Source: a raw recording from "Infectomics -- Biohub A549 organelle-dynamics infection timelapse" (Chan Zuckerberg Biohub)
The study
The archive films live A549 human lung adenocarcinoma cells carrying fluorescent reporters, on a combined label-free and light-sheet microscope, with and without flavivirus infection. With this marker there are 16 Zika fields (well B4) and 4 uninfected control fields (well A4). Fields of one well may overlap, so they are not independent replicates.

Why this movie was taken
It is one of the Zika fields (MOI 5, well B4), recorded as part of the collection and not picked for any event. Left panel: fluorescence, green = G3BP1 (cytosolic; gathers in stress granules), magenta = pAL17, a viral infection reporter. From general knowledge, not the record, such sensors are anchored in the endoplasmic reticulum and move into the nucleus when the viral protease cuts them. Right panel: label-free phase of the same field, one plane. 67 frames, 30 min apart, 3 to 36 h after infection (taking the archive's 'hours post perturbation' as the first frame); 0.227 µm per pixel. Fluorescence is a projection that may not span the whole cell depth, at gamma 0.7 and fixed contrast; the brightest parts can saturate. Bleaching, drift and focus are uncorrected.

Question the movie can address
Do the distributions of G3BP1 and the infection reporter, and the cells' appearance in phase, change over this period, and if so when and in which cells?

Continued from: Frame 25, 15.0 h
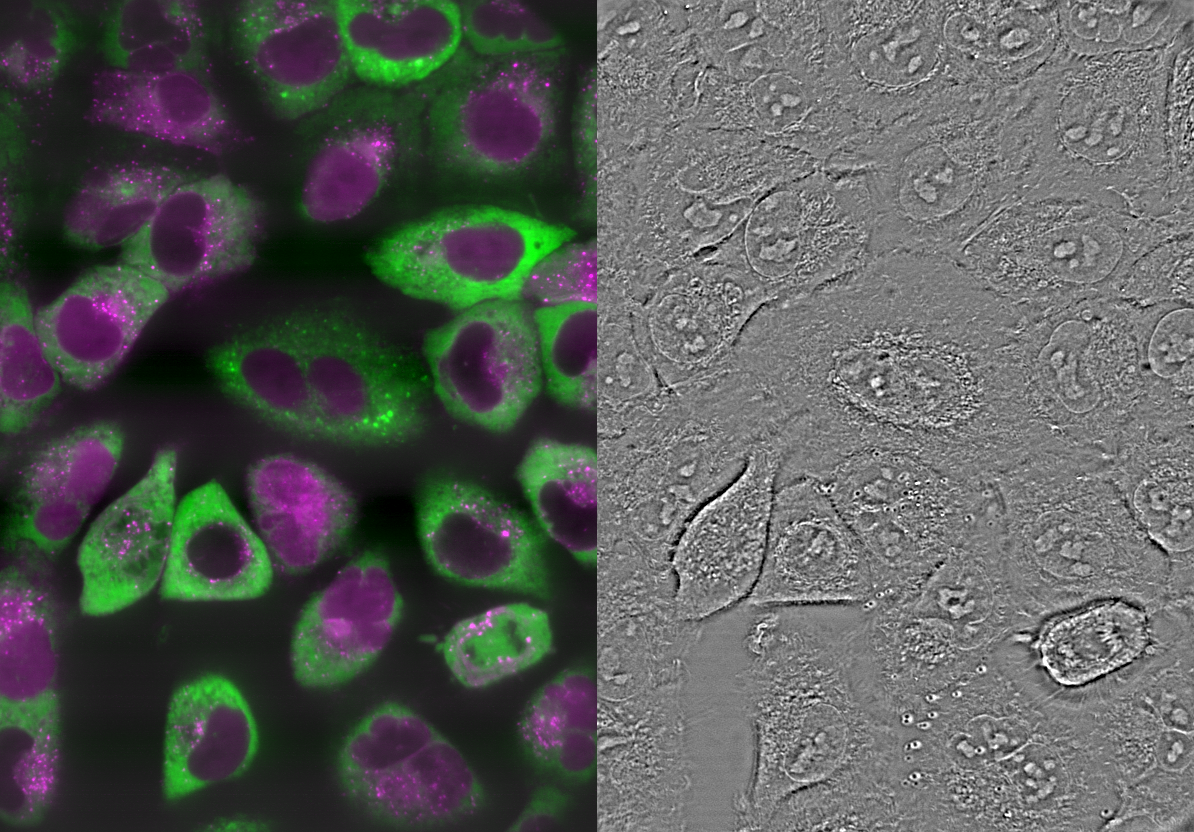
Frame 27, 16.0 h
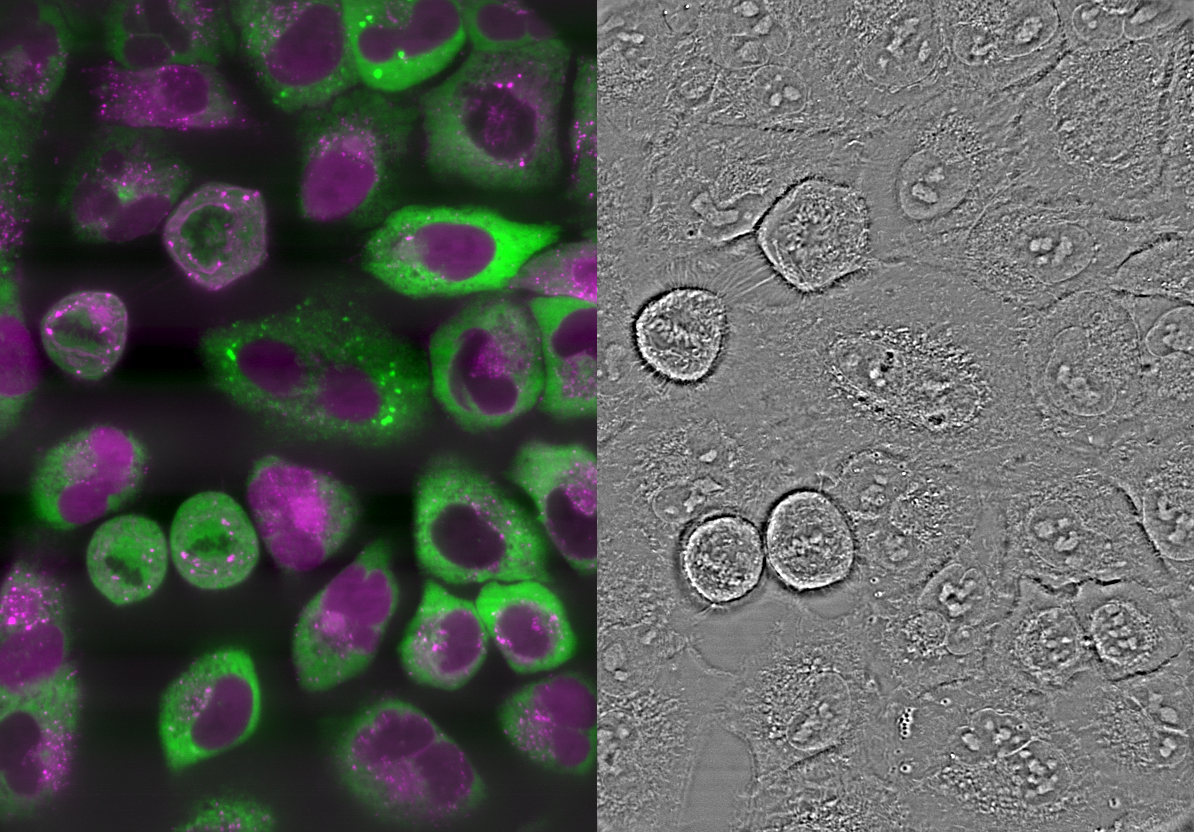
Cell division and stress-granule assembly now proceed side by side in different cells. The right-hand cell completes division: two daughters are present by 15.5 h, and by 16.0 h they have flattened and rebuilt nuclei that exclude G3BP1 and hold some reporter. Both cells of the bright pair round up, with a central band excluding G3BP1 that is probably aligned chromosomes, confirming mitosis in the left one. Two upper-left cells round up similarly, and the upper-right cell loses its smooth nuclear haze and distinct nucleoli, perhaps early mitosis. Division in so many cells argues against a field-wide cell-cycle block, though any of them may be uninfected.

The binucleate cell still holds its granules at 16.0 h, now larger and clustered at both ends, consistent with fusion or continued growth of condensates. In the strongly expressing top-edge cell, where reporter-free foci were already forming, they enlarge and brighten by 15.5 h and become fewer by 16.0 h; its left neighbour holds fewer and smaller ones. Several cells are therefore under translational stress at once. Their nuclear reporter shows no matching jump, leaving a viral trigger unproven.

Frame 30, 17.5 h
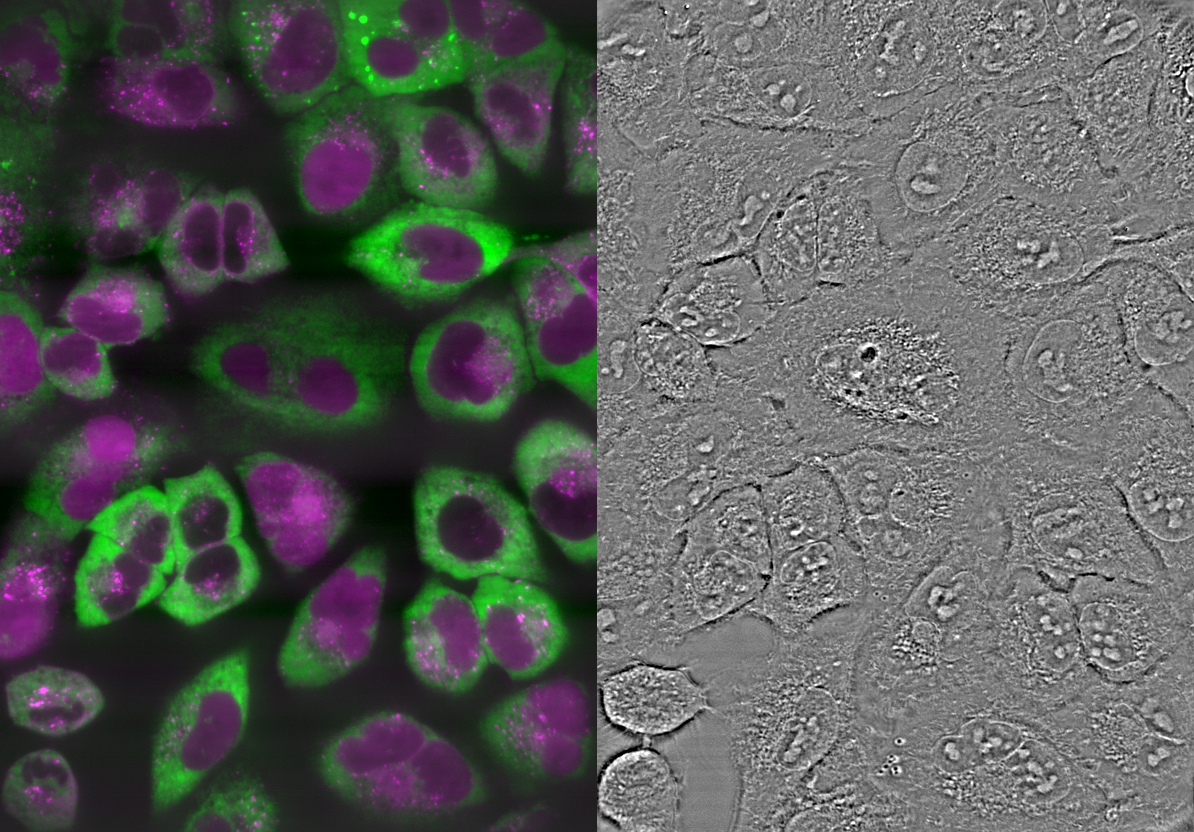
The binucleate cell dissolves its stress granules. Fewer foci remain at 16.5 h, and by 17.0 h G3BP1 is diffuse again and stays so. Granules lasting roughly two hours suggest that translation recovered, perhaps through GADD34-PP1 reversing eIF2α phosphorylation, or that the virus suppressed them. Neither mechanism is labelled. Both nuclei retain reporter and the cell remains spread, so granule loss is not collapse, although a refractile vacuole enlarges among its organelles. The top-edge cell keeps large foci, so recovery is cell-specific.

The bright pair produces four daughters by 16.5 h, which then flatten with dark nuclei. Both upper-left cells also divide, and the upper-right cell forms a metaphase-like plate before two daughters appear by 17.5 h, confirming its mitosis. A lower-left cell rounds at 17.0 h and becomes two.

The vesicle-laden cell and its multinucleate neighbour keep strong nuclear reporter without dividing. This contrast may reflect uneven infection, but mitosis itself could redistribute cleaved reporter.

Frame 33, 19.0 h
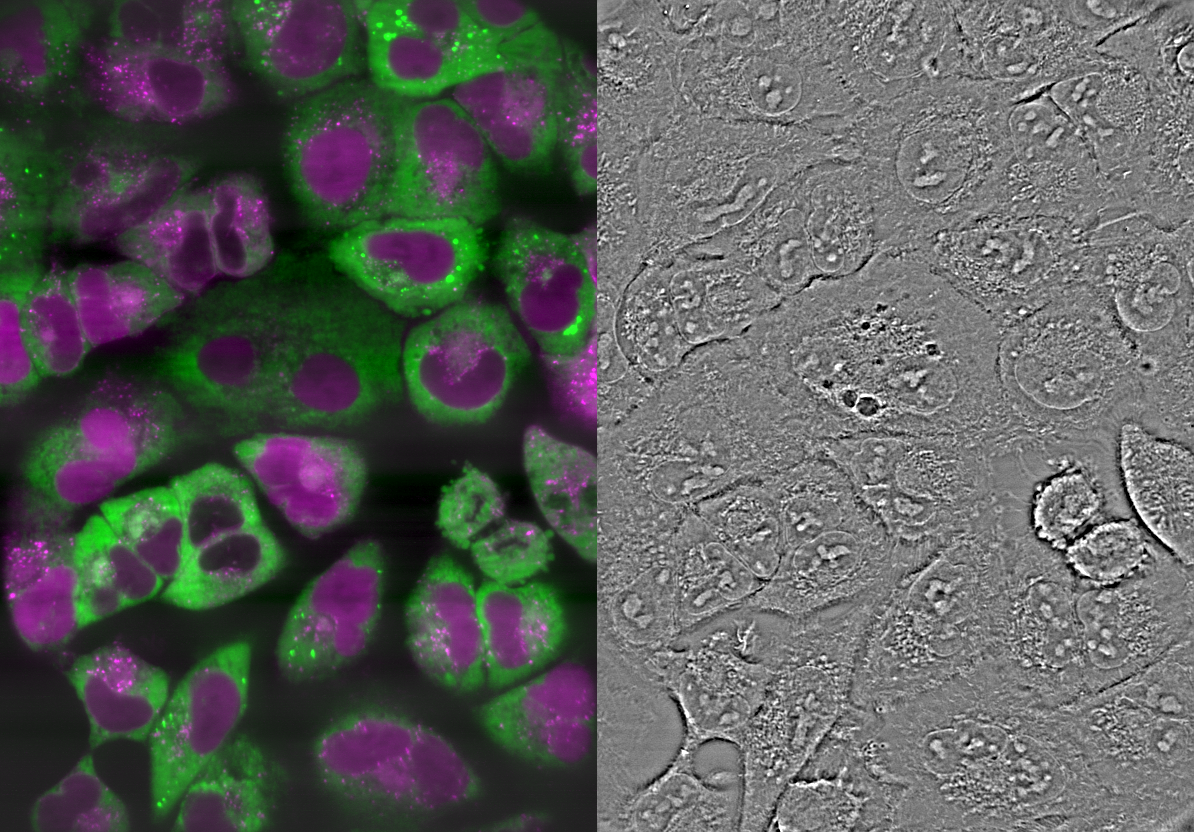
Stress-granule assembly spreads to more cells. The strongly expressing cell above the binucleate cell keeps G3BP1 diffuse at 18.0 h, fills with foci by 18.5 h, and has fewer, mostly peripheral ones at 19.0 h, consistent with fusion or partial dissolution. Its right-hand neighbour forms small foci at 18.5 h and a large cluster by 19.0 h, and reporter-free foci appear in two elongated lower cells. In the first cell, nuclear reporter rises by 18.0 h, before the granules. That order fits protease activity followed by a dsRNA-PKR response, though focus or shape could contribute and neither is labelled.

The binucleate cell spreads with G3BP1 still diffuse, but its vacuoles multiply and enlarge. Swollen ER or endolysosomes are possible, so granule loss did not mean full recovery.

A dark-nucleus right-hand cell loses its envelope at 18.0 h, aligns a metaphase plate at 18.5 h and divides by 19.0 h, its daughters blebbing. Its right neighbour then loses its nuclear boundary and contracts, probably entering mitosis.

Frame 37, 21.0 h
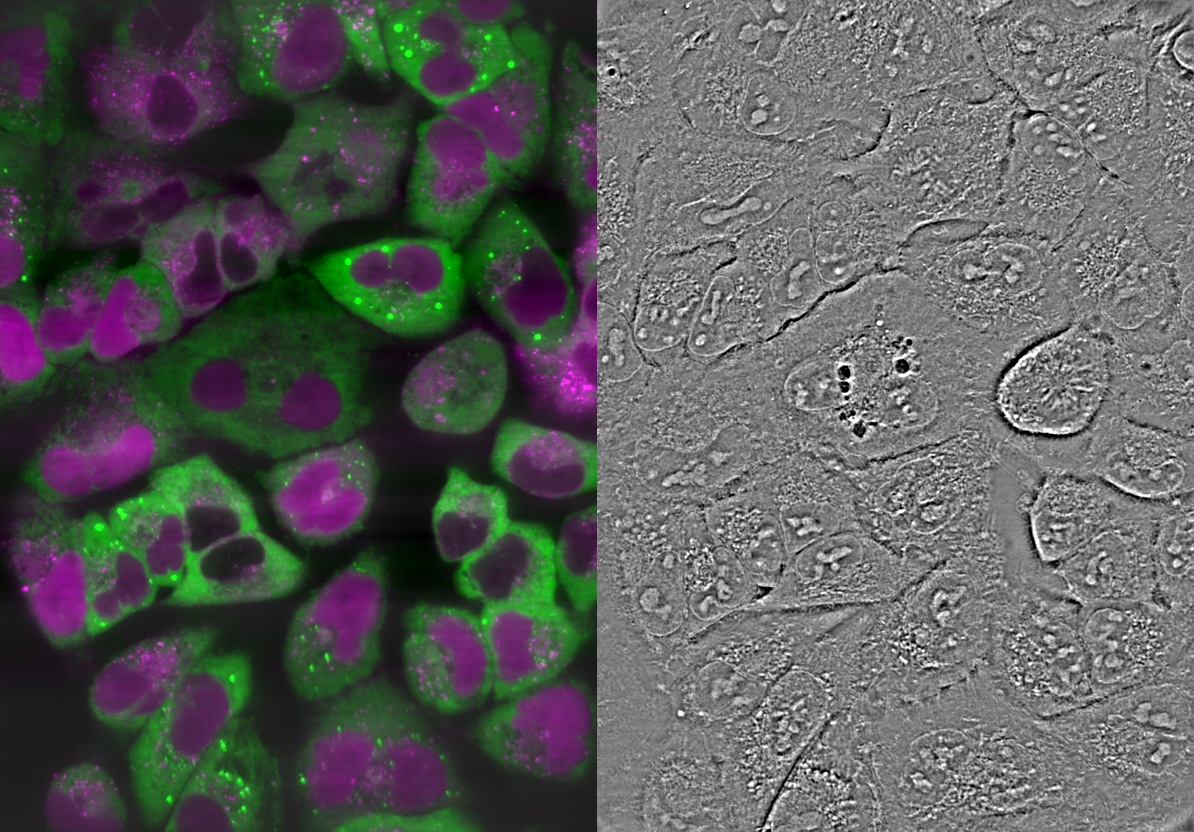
Several cells now hold stress granules for longer, while others still divide. In the strongly expressing cell above the binucleate cell, fewer, rounder G3BP1 foci persist through 21.0 h. Its right-hand neighbour's peripheral cluster gives way to separate round foci, suggesting mobile, liquid-like condensates. Foci also increase in the elongated lower cells and appear in the left daughters of the bright pair, one with a fairly dark nucleus, so detectable nuclear reporter does not predict granules reliably.

The right-edge cell aligns a plate at 19.5 h and divides by 20.0 h, while the blebbing daughters rebuild nuclei by 19.5 h and spread. Between 20.5 and 21.0 h, the cell right of the binucleate cell and a larger upper cell lose their nuclear boundaries, probably entering mitosis. Their nuclear reporter disperses as G3BP1 enters, consistent with a soluble nuclear pool. This weakens my 17.5 h contrast: reporter-positive cells apparently can enter mitosis.

The binucleate cell keeps G3BP1 diffuse and its vacuoles gather between the nuclei, without visible lysis.

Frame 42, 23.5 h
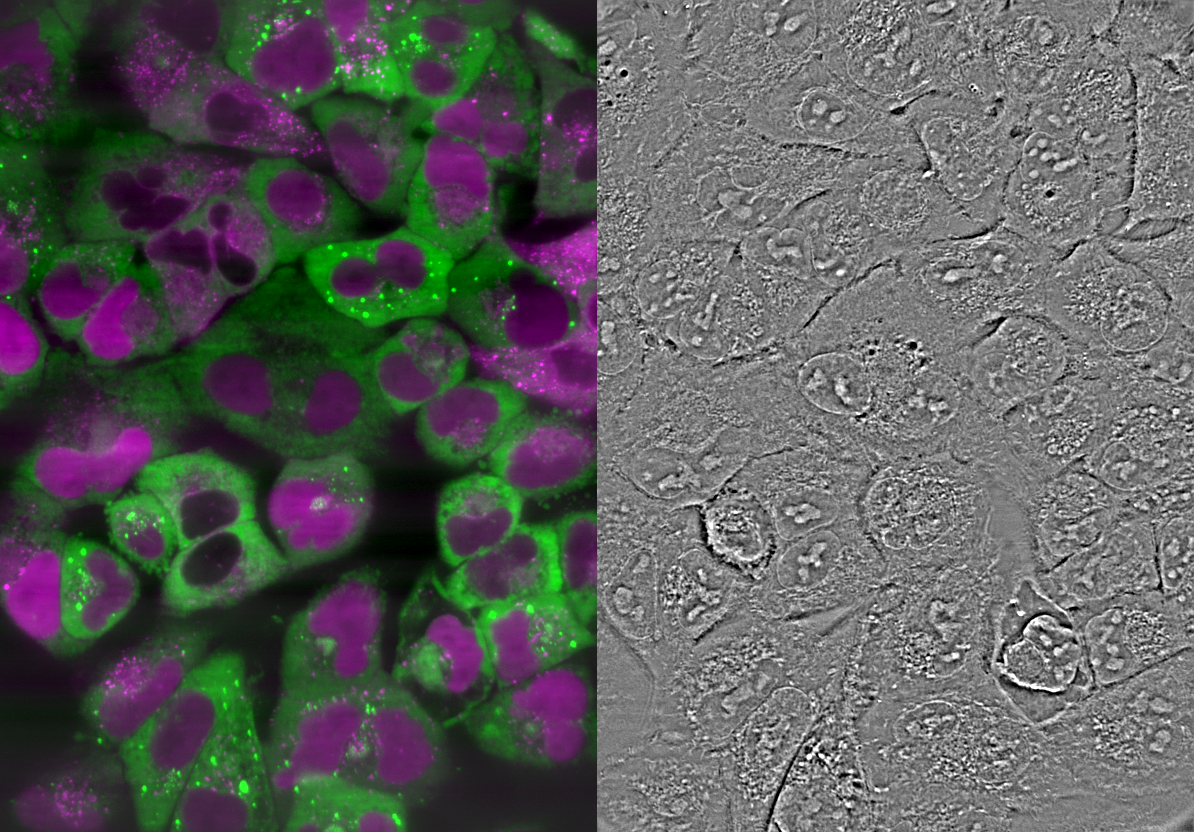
Large fluid-like compartments now open in one reporter-positive cell while others still finish dividing. In the lower-right cell, the strongly reporter-positive nucleus and its perinuclear organelles draw into a refractile central body by 22.0 h, and spaces excluding both markers open around them through 23.5 h. A thin rim and strands containing G3BP1 keep the cell's outer outline, so giant vacuoles are more likely than simple retraction, which could also leave such a rim. In other work Zika causes paraptosis-like vacuolation (PMC7508361), but no ER or endosome marker tests that here, and the cell has not visibly lysed. The upper left daughter of the bright pair, which already held stress granules, shrinks and stays compact from 22.0 h, keeping its G3BP1 foci.

G3BP1 and reporter patches also sit in nuclear indentations in the lower-right cell, the cell below the binucleate cell and another lower down. Zika is known to build perinuclear ER replication sites that indent nuclei, so these may be such sites, though neither marker identifies one.

The cell right of the binucleate cell divides by 22.0 h and the larger upper cell by 23.0 to 23.5 h; reporter re-enters the daughters' nuclei, supporting a soluble pool. The binucleate cell's vacuoles enlarge to 22.0 h, excluding G3BP1, then shrink, so the swelling is partly reversible.

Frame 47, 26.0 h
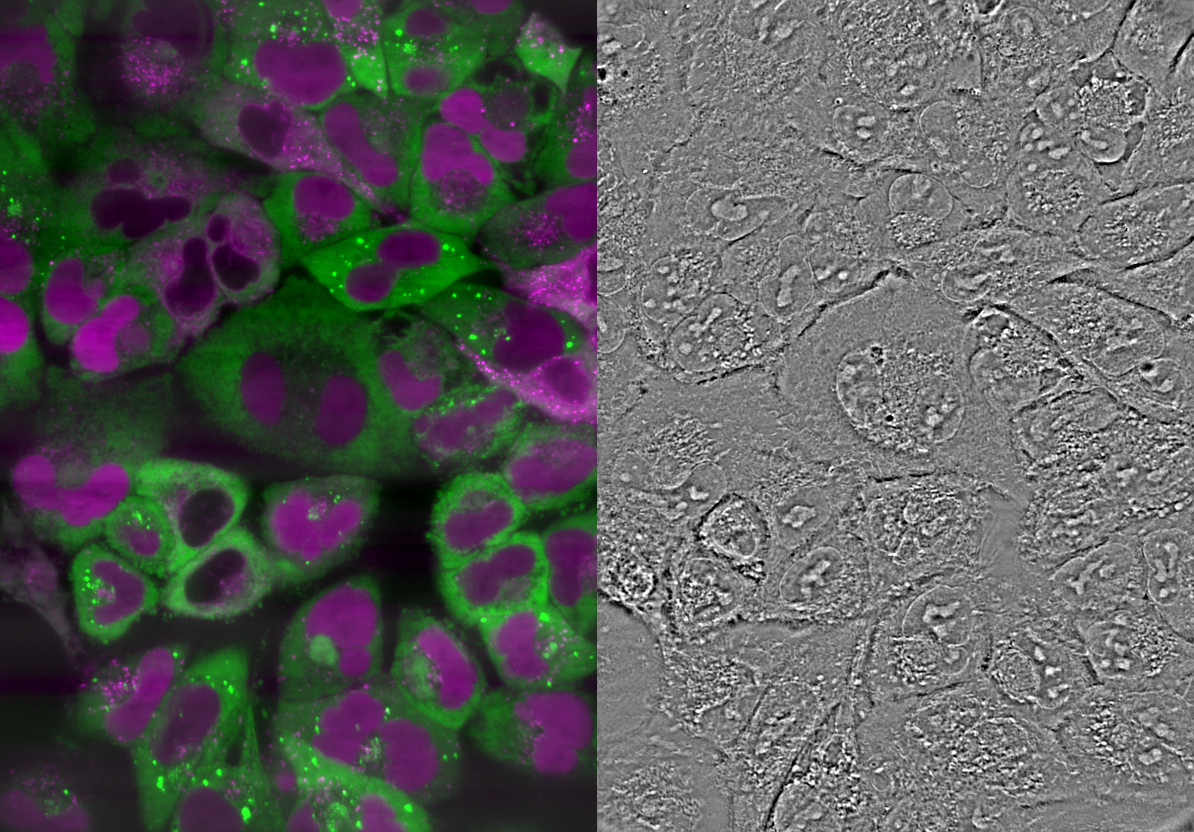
The first probable cell death occurs at the left edge, beside the compact daughters of the bright pair. A cell whose nucleus was strongly reporter-positive through 24.5 h turns coarsely granular and retracts by 25.0 h. Its nuclear signal drops abruptly, then fades further to 26.0 h, leaving a shrunken remnant and a wider gap. Soluble reporter leaking through a ruptured membrane would explain this, though some signal may have left the field with the cell. Strong prior nuclear reporter fits late infection, but one death cannot show that Zika caused it.

The lower-right cell refills its marker-excluding compartments with G3BP1 by 24.5 h, nucleus and reporter intact, so even large swelling is survivable. It keeps G3BP1 in its nuclear indentation. Similar spaces now open elsewhere: by 25.5 to 26.0 h small dark compartments bounded by thin G3BP1 strands ring the organelles of an upper-right reporter-positive cell, which becomes refractile, and of the upper daughter right of the binucleate cell. Vacuoles are likelier than gaps from retraction, because the strands keep the cell's outline.

Stress granules persist in the strongly expressing cell above the binucleate cell, whose own vacuoles shrink further while G3BP1 stays diffuse. The upper left daughter of the bright pair remains compact with foci, so stress does not lead promptly to death.

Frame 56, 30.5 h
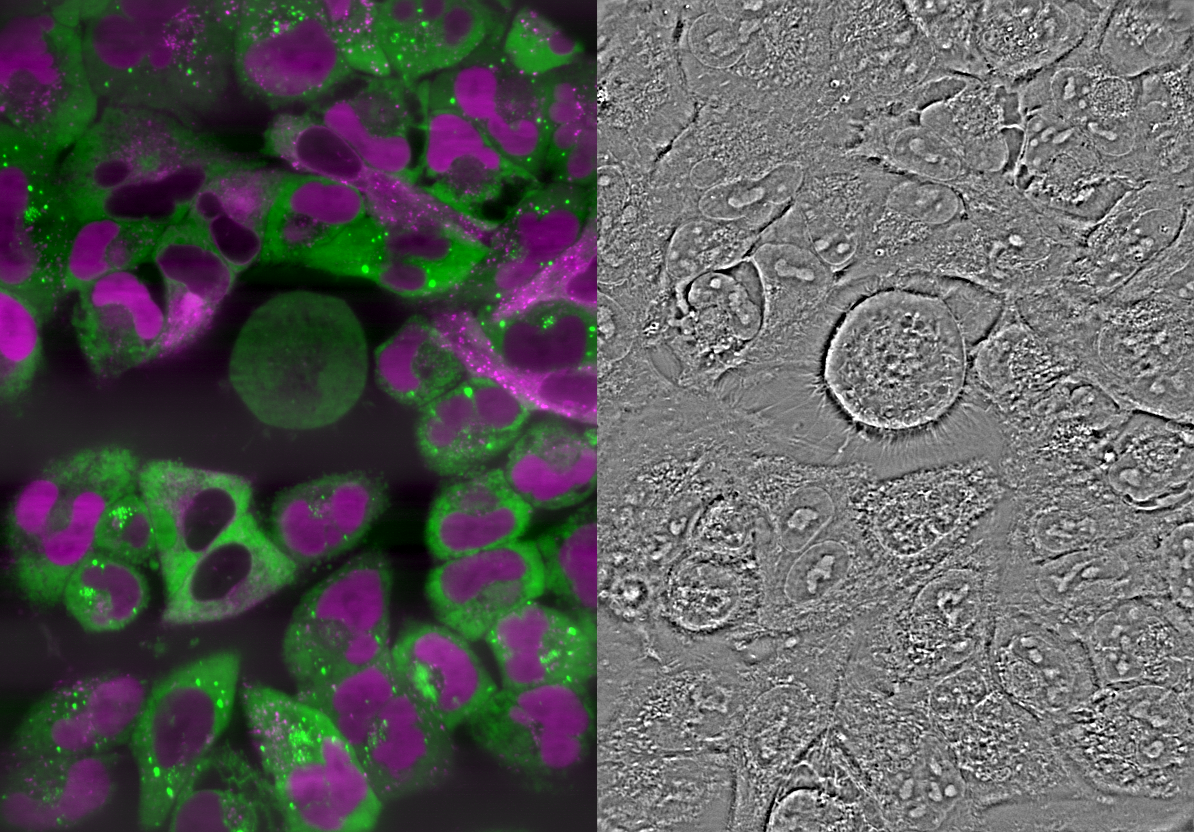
The central binucleate cell now enters mitosis, although it earlier formed stress granules, grew vacuoles and gained nuclear reporter. Both nuclei stay bounded through 28.0 h. By 29.0 h their boundaries are gone, reporter has dispersed and G3BP1 has entered the former nuclear space, as expected when envelopes break down and release a soluble pool. By 30.0 h the cell has rounded, leaving fine retraction fibres anchored to the substrate. Its smooth edge and retained G3BP1 argue against lysis. It has not divided by 30.5 h; two nuclei sharing one mitosis probably mean extra centrosomes and a possible multipolar spindle, but neither is labelled.

In the upper-right cell, the marker-excluding space swells to about 160 µm² by 29.5 h, almost encircling nucleus and organelles, then vanishes by 30.0 h as G3BP1 refills the cytoplasm. Such abrupt loss suggests a giant vacuole emptying, perhaps to the outside, though respreading over a gap is possible. The compartments right of the binucleate cell likewise close by 29.0 h, while new ones open in the upper-right cell's neighbours.

Stress granules in the strongly expressing cell above weaken by about a third from 28.5 h without disappearing. The left daughters of the bright pair keep theirs, and the right daughters' nuclei stay dark. In the cell below the binucleate one, the G3BP1 patch in the nuclear indentation swells, then disperses by 29.0 h, weakening my suggestion of a stable replication site.

